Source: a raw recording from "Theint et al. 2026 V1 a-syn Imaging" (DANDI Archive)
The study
Lewy body dementias involve alpha-synuclein aggregates in cortical neurons and impaired visual perception. The authors inject primary visual cortex (V1) of Thy1-jRGECO1a mice with alpha-synuclein pre-formed fibrils, which seed aggregates, or a control solution, and image the awake mice through a cranial window over the following months.

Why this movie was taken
It is one of many sessions collected to compare spontaneous and visually evoked activity. Mouse 649, awake and head-fixed, 5 months after injection; the file does not say which injection. Upper layers of V1, depth not given. By protocol, gratings drifting in one of 8 directions were shown to the opposite eye for 1 s, with 3 s of gray between; onsets and directions are not in the file. Left: jRGECO1a fluorescence, brighter in neurons and their processes when they fire; aggregates are not reported. Right: same field, dF/F against each pixel's 30th percentile, 0% black to +83% white, smoothed; its faint flickering grain is photon noise. Excerpt 0 to 59.6 s, 150 frames, about 0.4 s each (4 raw frames averaged, aligned); motion in depth remains. Pixels 1.1 µm; orientation may be rotated or mirrored.

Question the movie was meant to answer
Which neurons and processes, if any, change activity during the grating session, when, and how strongly?

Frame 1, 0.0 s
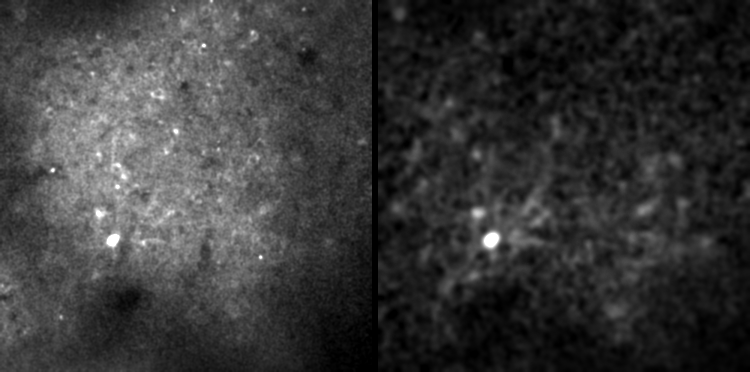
This is a patch of upper-layer visual cortex in an awake mouse, where Thy1 drives jRGECO1a mainly in excitatory pyramidal neurons. When such a neuron fires, calcium enters through voltage-gated channels and binds the sensor, which brightens within tens of milliseconds. In V1 of anaesthetised mice from four lines of this kind the signal then halves in about 0.1 to 0.2 s (PMC6181368), so one that stays high for over a second implies continued firing. Many V1 neurons normally prefer certain grating directions, and locomotion and arousal also modulate them. The session asks which cells and processes still respond five months after injection, although the undisclosed injectate and stimulus times mean this movie alone cannot tie activity to aggregates.

Activity is already sparse and uneven. One soma-sized body, probably a neuron, sits above the top of the dF/F scale, at least 83% over its own baseline, so its brightness is not simply high sensor expression. A smaller body beside it is raised by about 60%, and faint strands nearby are weakly elevated, probably dendrites or axons, though their parent cells cannot be traced. The neuropil, the felt of fine processes giving the diffuse fluorescence, is lifted by roughly 10%, which could be broad input, arousal or the depth of this section. Several ring-shaped somata, with sensor in the cytoplasm around a dim nucleus, are visible but quiet. The dark patches are probably vessels or their shadows. Whether the bright cell is just starting to fire or already declining cannot be told yet.

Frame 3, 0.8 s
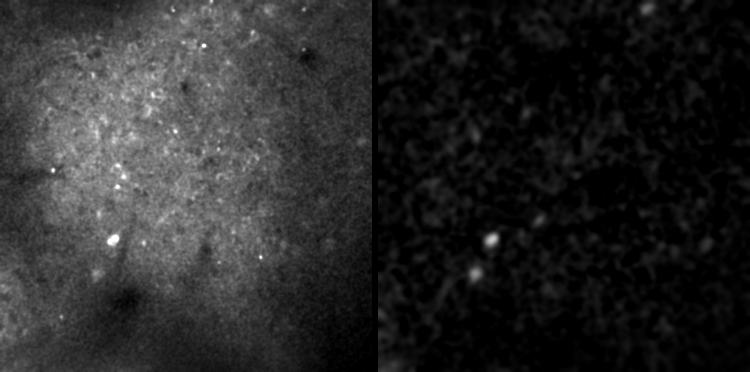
The bright cell is probably coming down from a calcium transient. It stays above the 83% ceiling at 0.4 s, then falls clearly below it by 0.8 s while remaining well above its baseline. This would fit calcium being cleared and jRGECO1a unbinding after a burst ends.

The tissue has probably also moved in depth, however. The ring-shaped somata seen at the start have faded or lost their outlines, different fine texture has appeared, and the dark vessel shadows have sharpened. The decline could therefore be partly the cell leaving focus, and the same applies to the neuropil and faint strands, which drop together.

The small neighbour has faded. A body on the opposite side of the bright cell has brightened and persists, while another, along the line of the strands, peaks at 0.4 s and mostly fades. These may be brief activations or structures crossing the focal plane. Awake mice often move the brain this way when they run or shift posture, but behaviour was not recorded here.

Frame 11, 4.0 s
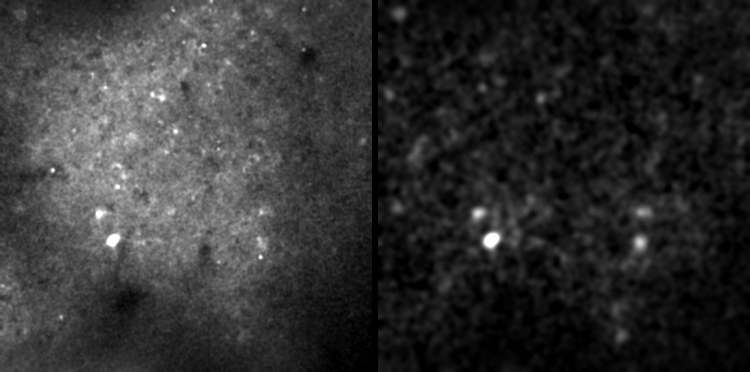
The bright neuron finishes its decline and then brightens fully again, probably by firing. Its signal is low by about 2 s and flat until 3.6 s, then passes the 83% ceiling by 4.0 s. A rise within one frame after a slower decay fits a new burst. The slow decline itself, over more than a second, outlasts the sensor's own decay and so would need tapering firing, a shift in focus, or both. The small neighbour brightens with the bright neuron, to about two thirds, as do faint processes nearby, suggesting shared input or connected structures.

The body on its opposite side, beside the large vessel shadow, peaks near 1.6 s at about 70% and fades by 2.4 s, when no cell stands out. Another body beyond it rises with it at 1.6 s only. Across the field, a body brightens at 3.6 s and is joined by a second at 4.0 s, so activity is not fully synchronous.

Two activations about 4 s apart match the trial cycle, but cannot establish a grating response. The fine texture at 4.0 s resembles that at 0 s, when the pair was also bright, so a return to the same depth is a serious rival to firing.

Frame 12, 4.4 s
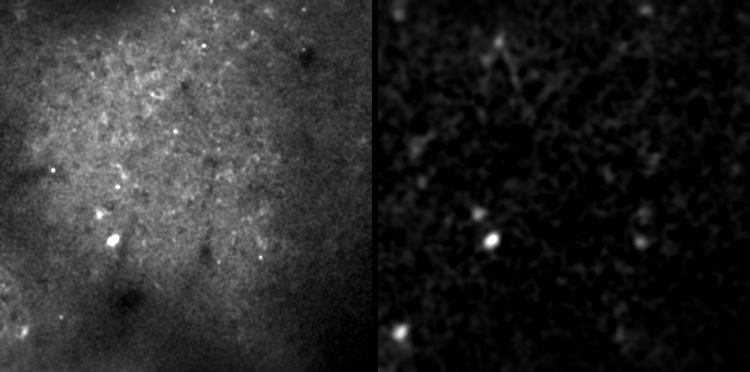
Activity is passing from one set of structures to another rather than rising across the whole patch. The bright neuron remains near the top of the dF/F scale, with only a slightly smaller saturated core, so its calcium is still high and it has probably only begun to decline. Its small neighbour and the two bodies across the field have already dimmed, and the nearby strands and diffuse neuropil have sunk toward baseline. This fits a brief, partly shared activation whose smaller responses fade first.

Meanwhile, a body far from this group, near the edge of the field, brightens strongly within one 0.4 s frame in both dF/F and raw fluorescence, probably a neuron starting a burst. A thin forked process elsewhere also rises weakly, perhaps a dendrite with calcium entering along its branches; no parent soma can be traced.

Ring-shaped somata and fine texture change again, so motion in depth could contribute to the newcomers and to the general dimming.

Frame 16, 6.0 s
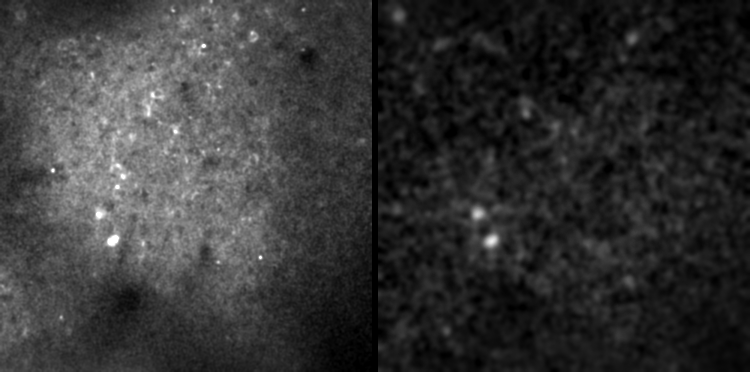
The two neighbouring bodies probably enter a third shared activation after the distant edge cell finishes its own. The bright neuron falls from the top of the scale at 4.4 s to near baseline by 5.6 s, slower than the sensor alone would fade, so firing may have tapered. The edge cell peaks later, passing the ceiling at 4.8 s and staying high at 5.2 s before falling steeply, so the two transients overlap but are staggered.

By 6.0 s, the bright neuron and its small neighbour rise together within one frame while the edge cell stays quiet. Diffuse neuropil also lifts, by about 10%, which could reflect broader synaptic input or arousal.

Motion is a strong rival explanation for the pair: ring-shaped somata reappear as it brightens, and the bright neuron looked smaller and lobed while dim, as if sectioned at another depth. A return after only 2 s also weakens the suggested match of the pair to the 4 s trial cycle.

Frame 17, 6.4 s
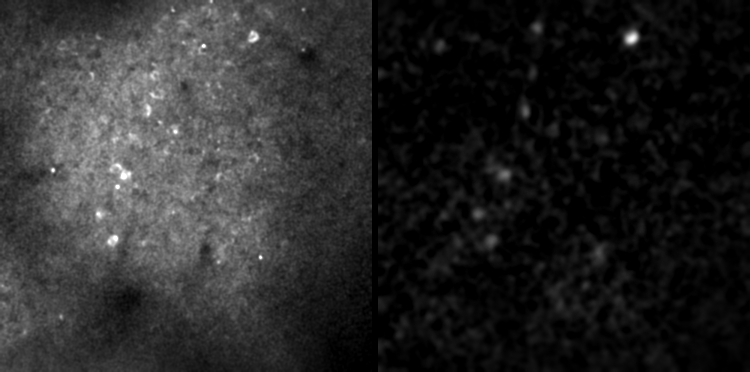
The shared activation of the pair was short. The bright neuron and its small neighbour fall from strongly raised to weakly raised within one 0.4 s frame, and the lift in the neuropil disappears with them. Because jRGECO1a can halve in 0.1 to 0.2 s in such mice (PMC6181368), unbinding after a brief burst could account for this drop by itself. Motion remains possible, since the bright neuron's solid body now looks ring-like and lobed, suggesting a section through its dim nucleus; the 6.0 s rise may also have been partly motion.

As the pair dims, a ring-shaped soma across the field, faintly raised at 6.0 s, brightens strongly in both dF/F and raw fluorescence. Its cytoplasm lights up around a dark nucleus, as expected for a firing neuron, although its outline is also larger and clearer, so a better-centred section could contribute. A body close to the pair rises more modestly. Most other somata remain near baseline, so any firing is still sparse.

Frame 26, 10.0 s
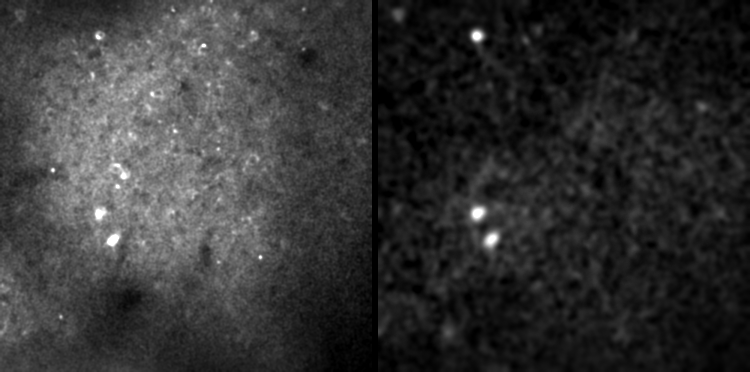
The pair lights up together again, after other cells have taken their turn. The ring-shaped soma's transient is nearly gone by 7.2 s, when the whole field, neuropil included, dips below baseline. The body close to the pair then rises at 7.6 s, eases, and passes the ceiling by 8.8 s before fading by 9.6 s. The section stays similar through that last rise and early fall, so calcium entry and clearance explain it better than motion. A body near the far edge, raised from 8.8 s, peaks later and fades by 10.0 s.

At 10.0 s the bright neuron and its small neighbour jump past the ceiling, 4 s after their previous rise. From 7.6 to 9.6 s the bright neuron had been dimmer than its own baseline, as if out of focus, and the section changes just as the pair returns. Firing is probable, but refocusing must exaggerate the jump. A distant soma, weakly raised at 9.6 s, saturates with them, and diffuse neuropil lifts by about 10%, which fits shared input or arousal. The pair's uneven intervals still cannot identify a grating response.

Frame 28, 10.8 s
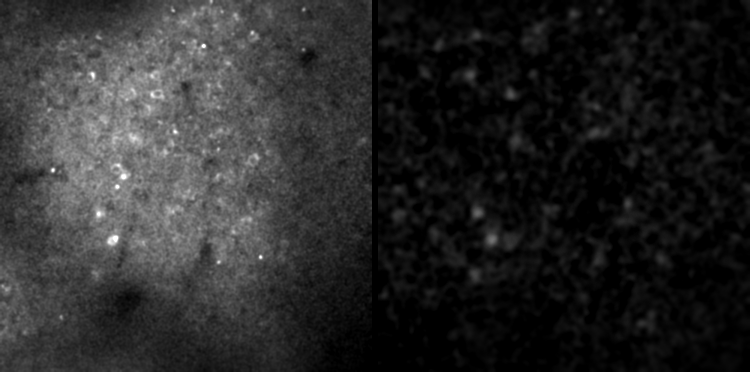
The shared activation fades, with the cells dropping out at different times. The distant soma, which had begun rising first, is already only moderately raised by 10.4 s, and the small neighbour has dimmed, while the bright neuron stays near the ceiling. It may have held more calcium or fired longer; clipping of its peak hides which. At 10.4 s, faint oblique strands near the pair suggest lingering calcium in dendrites or axons, but they fade into the background by 10.8 s.

The final drop is probably part clearance, part motion. By 10.8 s the pair is only weakly raised, and the diffuse neuropil settles back from its lift to its usual level, a few percent above baseline. Meanwhile, many quiet ring-shaped somata sharpen, the distant soma almost vanishes from raw fluorescence, and the bright neuron again looks ring-like, as at 6.4 s. The focal plane has therefore probably shifted, so neither the fall rates nor the end of the neuropil lift can be read as pure calcium kinetics.

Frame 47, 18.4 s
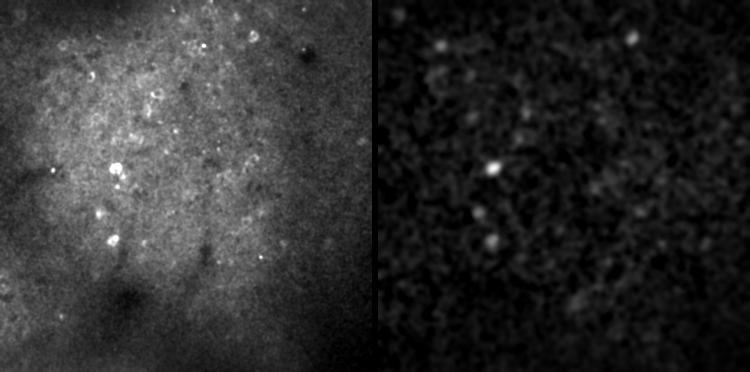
Firing passes through several neurons between two further activations of the bright neuron. It passes the ceiling again at 11.2 s, with its small neighbour strongly raised, and falls over about a second. The neighbour then rises first at 14.0 to 14.4 s, with the bright neuron only weakly raised, and the bright neuron jumps past the ceiling almost alone at 17.6 s. Their coupling is loose, though the section changes at both jumps and refocusing could contribute.

The body beside the large vessel shadow behaves differently. It is raised at 12.0 s, near the ceiling from 12.8 to 13.6 s, low by 14.4 s and back at 16.0 s. Its signal lasts too long for one brief burst and does not follow the bright neuron's section, so it probably fires repeatedly. A body across the field is raised at 12.0 s, then again at 16.0 and 17.2 s, and several others take single turns.

At 15.6 and 17.2 s most of the neuropil falls below baseline, which may be motion rather than suppression.

By 18.4 s a ring-shaped soma near the pair brightens to near the ceiling as the bright neuron declines through about 40%. Its ring was already complete at 14.0 s with under 30% dF/F, so firing explains this better than coming into focus. These partly repeating sets fit sparse, selective activity, without identifying gratings as the cause.

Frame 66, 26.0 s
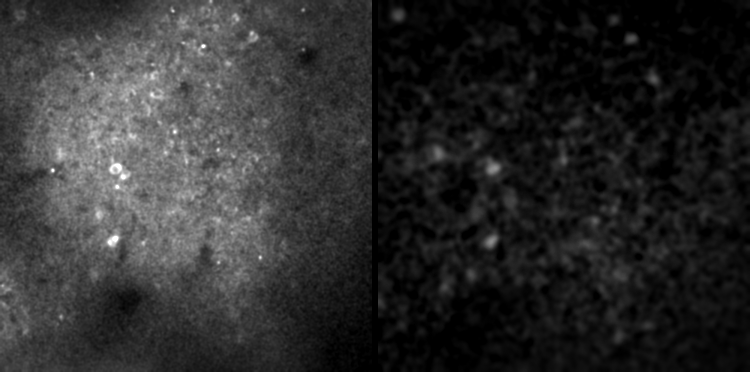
The familiar pair probably fires strongly together again, after other cells have taken their turn. At 19.2 to 19.6 s the whole field falls below baseline, and the pair and the nearby ring-shaped soma shrink, so motion in depth probably adds to that soma's fall. The ring-shaped soma across the field that fired at 6.4 s then builds through 20.4 s to near the ceiling at 20.8 s. At 22.0 s the small neighbour rises almost alone, and by 22.4 s activity includes a soma touching the nearby ring-shaped one and two small bodies farther off.

The bright neuron joins by 22.8 s. The pair then waxes and wanes, dipping at 23.2 and 24.0 s, before both members approach or pass the ceiling from 24.4 to 24.8 s and the bright neuron holds there to 25.2 s. Nearly a second at the ceiling implies sustained firing. The ring-shaped soma stays low, which argues against a general brightening and suggests partly separate input, though focus may shape the dips. A corner cell and two others peak around 25.2 s, and the body beside the vessel rises at 24.0 s.

By 26.0 s the small neighbour is near baseline and the bright neuron only moderately raised. The ring-shaped soma rises by about 40%, but its outline also sharpens, so refocusing may contribute.

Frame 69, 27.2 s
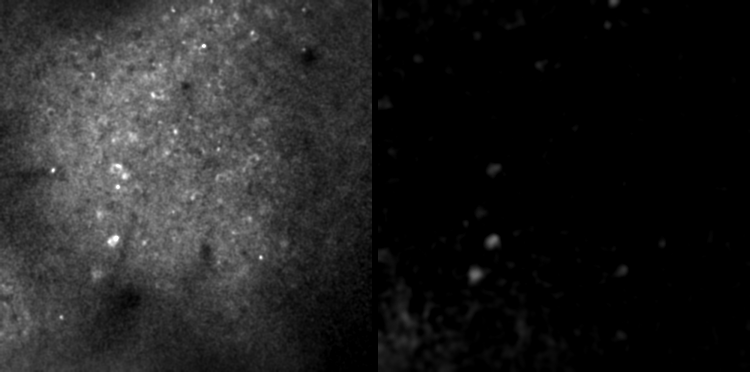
The bright neuron probably fires again before its previous transient has fully cleared. At 26.4 s a short upright structure lights up about 10 µm from the small neighbour's body, on the side toward the bright neuron, perhaps one of the neighbour's processes; the neighbour's body itself follows at 26.8 s, when the bright neuron peaks at about 60%. The ring-shaped soma stays moderately raised with them, along with a short strand leaving it, possibly a proximal dendrite. Across the field, one body rises at 26.4 s and a second at 26.8 s. The diffuse neuropil hardly lifts, which favours selective recruitment.

By 27.2 s nearly the whole field falls below baseline within one frame. The ring-shaped soma shrinks to an arc and the bright neuron looks lobed, so motion in depth probably contributes, and the fall cannot be read as silencing. The body beside the large vessel shadow rises against this drop, perhaps firing, but it has appeared with this lobed section before, so refocusing is an alternative.

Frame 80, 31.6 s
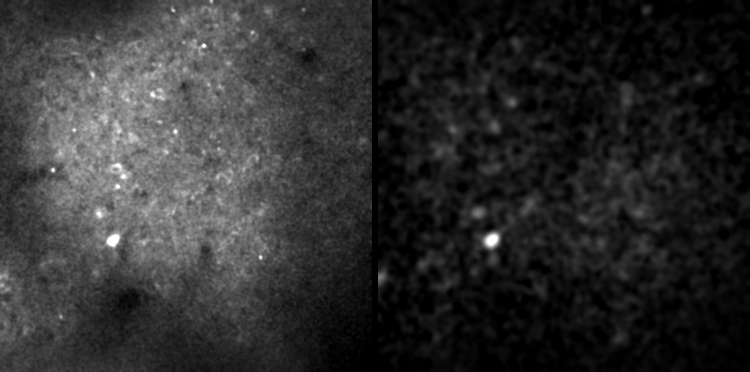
Firing probably passes through three separate groups before returning to the bright neuron. By 28.0 s, the bright neuron and ring-shaped soma are near baseline. The body beside the large vessel shadow dims, then passes the ceiling at 28.8 s, joined by two bodies farther out. It is still high at 29.6 s while its companions have faded; a genuine transient is likely, but its loss by 30.0 s coincides with another change of section, so that fall is not pure clearance.

At 30.0 s the ring-shaped soma and small neighbour rise, with the bright neuron only weakly raised. A ring-shaped soma across the field builds to a peak at 30.8 s, its cytoplasm clearly brighter.

By 31.6 s these have faded and the bright neuron passes the ceiling, its neighbour only modestly raised. The pair's coupling is thus variable. A faint oblique strand extends from the bright neuron, possibly a dendrite carrying calcium. Neuropil lifts slightly, so arousal or motion may contribute.

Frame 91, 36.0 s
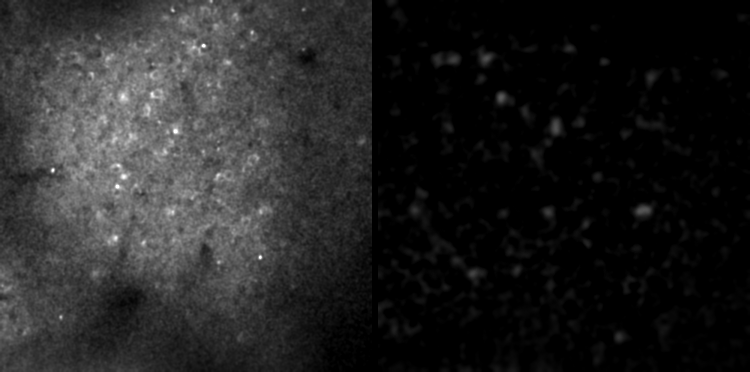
The small neighbour joins the bright neuron's burst within one frame, then activity passes to other cells as the pair quietens. Both members are above the ceiling at 32.0 and 32.4 s, with a body in a far corner also saturating and the neuropil lifted by over 10%. Such a sustained plateau implies continued firing. The neighbour stays near the ceiling at 33.2 s while the bright neuron has dimmed, so its transient starts and ends later. This fits partly separate firing, though the bright neuron's slight rebound at 33.6 s may be refocusing.

Both are still raised by about 40% at 34.4 s, as ring-shaped somata sharpen and the neuropil lifts a second time, so their decline probably mixes waning activity with motion. A body beyond the ring-shaped soma builds unevenly from 33.6 s to a peak at 35.2 s, when another across the field also brightens. Both rise against a neuropil drop, favouring selective firing.

By 36.0 s both have largely faded and most of the field is below baseline. The bright neuron has shrunk to a faint, lobed remnant in raw fluorescence, so a depth shift probably contributes, and this is not clear evidence of suppressed activity.

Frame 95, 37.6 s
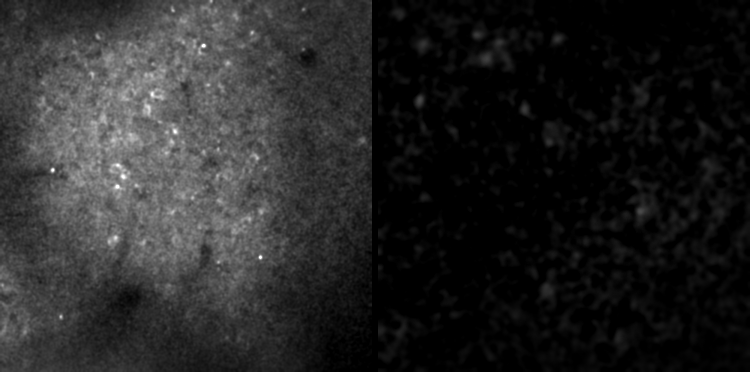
Firing probably passes through three widely separated cells within about a second, then the patch goes quiet. A compact mid-field body rises to about 60% by 36.4 s in both dF/F and raw fluorescence, then is only weakly raised at 36.8 s. That one-frame fall is within the sensor's reach after a brief burst, as the signal can halve in 0.1 to 0.2 s (PMC6181368), so no depth shift is needed.

The second is the edge cell that fired at 4.4 s, in the corner beyond the large vessel shadow; it builds at 36.4 s and peaks at about 50% at 36.8 s. The diffuse glow around it may be local neuropil calcium or out-of-focus light from the same cell. A third body, on the opposite side of the field, grows from 36.8 to 37.2 s while the neuropil around it dims, which favours firing over a general change in brightness.

By 37.6 s all three are near baseline. Neuropil is slightly lifted on one side only, and as fine texture also changed, uneven motion is as likely as local input.

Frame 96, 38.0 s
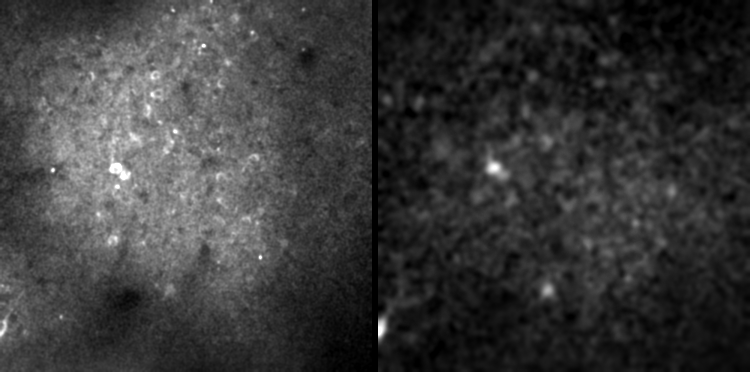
The quiet gap ends with several widely separated cells rising within one 0.4 s frame. The ring-shaped soma probably starts a new burst, climbing from near baseline to the top of the scale, while the original bright neuron and its small neighbour stay near baseline. The soma touching the ring-shaped one is moderately raised. A short thread leaving the ring-shaped soma is weakly raised, perhaps the proximal dendrite seen at 26.8 s. The ring-shaped soma had an equally complete ring at 34.0 s with under 30% dF/F, so refocusing alone is unlikely to explain this jump. Its stronger rises, near 18.4, 26.4, 30.4 and now 38.0 s, fall close to whole multiples of 4 s apart, as the trial cycle would predict.

A body at the edge of the field saturates too, but it is cut by the border, so sideways motion could inflate its rise. A body on the other side of the large vessel shadow from the one active at 28.8 s rises by about half; the earlier one is quiet.

Neuropil lifts broadly, by over 10%, as shared input or arousal could cause. But the section has clearly changed, so motion probably contributes to that lift and may exaggerate the jump.

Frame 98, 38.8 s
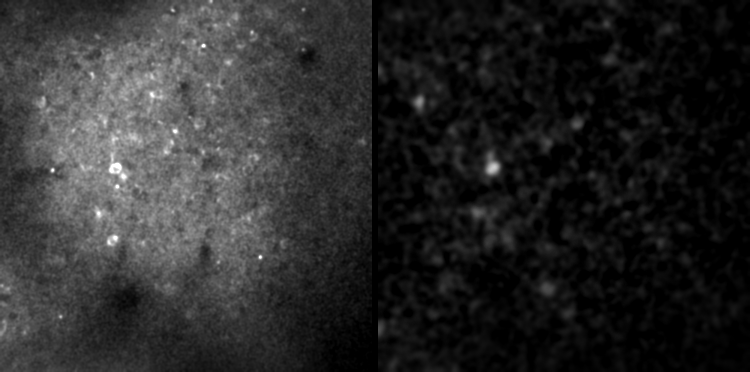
The ring-shaped soma's burst continues while a second cell joins late and the broader lift collapses. At 38.4 s the ring-shaped soma is still saturated, over a larger core, although the soma touching it has already dropped to near baseline, so any coupling between them is loose. A body on the far side of the ring-shaped soma, near the field edge, comes close to the ceiling within that same frame and brightens in raw fluorescence, probably a neuron starting its own burst just as the neuropil is falling. The original bright neuron stays quiet and its small neighbour is only weakly raised.

By 38.8 s both active cells are lower, the ring-shaped soma still raised by about 60% and the newcomer by about 40%. The newcomer's outline persists as it dims, which fits calcium clearance. The cell cut by the field border fades to weakly raised while its raw outline breaks up, so motion probably adds to its loss. The body near the large vessel shadow stays weakly raised.

Neuropil falls back over two frames from its lift to a few percent above baseline, as waning shared input or another depth shift could cause.

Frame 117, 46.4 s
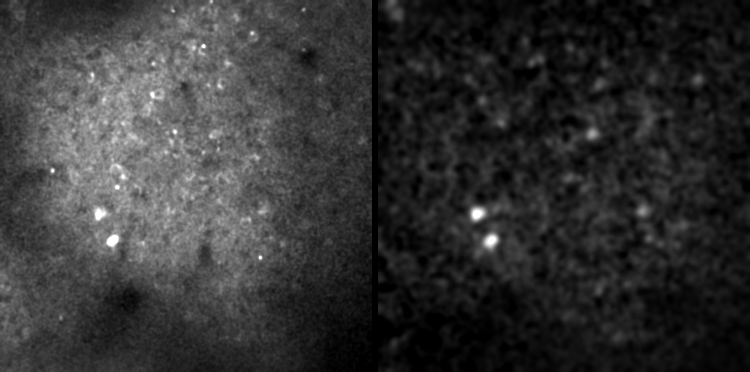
The original bright neuron and its small neighbour return to activity in two waves. The bright neuron is moderately raised at 41.6 s; both members are strongly raised by 43.6 s and near baseline by 44.4 s. The bright neuron then climbs from 45.2 s and is past the ceiling by 45.6 s, its neighbour lags, and both pass the ceiling by 46.4 s, their bodies bright and solid in raw fluorescence. A signal held high for over a second suggests repeated firing. However, the section at 46.4 s differs from that at 45.2 s, and neuropil lifts by about 10%, so motion probably helps, with shared input or arousal as alternatives for the lift.

A neuron beyond the ring-shaped soma reaches the ceiling at 45.2 s and is near baseline 1.2 s later, a briefer transient. The cell cut by the border saturates again at 39.2 s, as the field falls below baseline.

The ring-shaped soma is dim by 40.0 s. Its ring is bright again at 42.4 s, 4 s after its last peak, but with only about 40% dF/F, which supports its 38 s rise being mostly genuine firing. A faint oblique strand at 40.0 s may be a dendrite.

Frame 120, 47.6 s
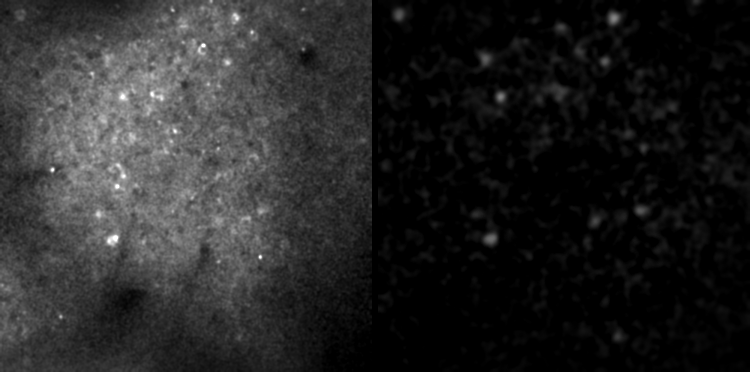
The original pair probably stops its shared burst at different times. The small neighbour fades first, lower at 46.8 s and only moderately raised by 47.2 s. The bright neuron, which led the build-up, is still saturated at 46.8 s and strongly raised at 47.2 s, so it probably fired longer or held more calcium. By 47.6 s the neighbour is near baseline and the bright neuron only weakly to moderately raised. A fade this slow outlasts the sensor's own decay, so firing probably tapered rather than stopping at once.

As they decline, a compact body beyond the ring-shaped soma, active at 35.2 s, brightens at 47.2 s in both dF/F and raw fluorescence, with weaker signal in structures nearby, and other scattered cells also rise. A cell across the field is high at the same time, as it was when the other two last peaked near 35 s.

At 47.6 s the neuropil falls back to about baseline. The bright neuron turns from solid to lobed and the fine texture changes, so motion in depth probably exaggerates the final drop and may contribute to the newcomers.

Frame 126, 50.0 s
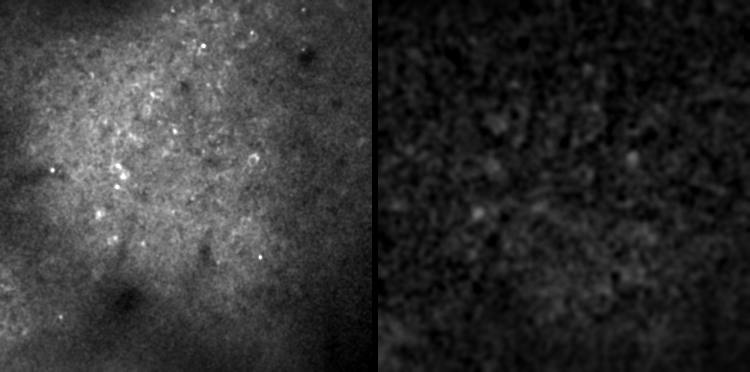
The small neighbour probably restarts firing while the bright neuron winds down. It jumps from near baseline past the ceiling by 48.0 s and stays close to it at 48.4 s. It dips to moderate at 48.8 s, then is strongly raised again through 49.6 s, which needs repeated firing. The bright neuron rebounds a little to about 45% at 48.0 s and is near baseline by 48.4 s, so their earlier shared burst did not bind them to fire together.

Other neurons take short turns. A mid-field soma rises at 48.4 s, with a faint strand below it at 48.8 s that may be a dendrite. As it fades, a compact body beside it peaks at 49.2 s. A cell at the field edge is strongly raised by 48.8 s, and the edge cell in the corner beyond the vessel brightens from 48.8 to 49.2 s. These staggered peaks as the neuropil falls favour selective firing.

By 50.0 s the small neighbour is only weakly raised, as neuropil lifts and several ring-shaped somata sharpen. A depth shift probably exaggerates its fall and contributes to the lift, although arousal or shared input remains possible.

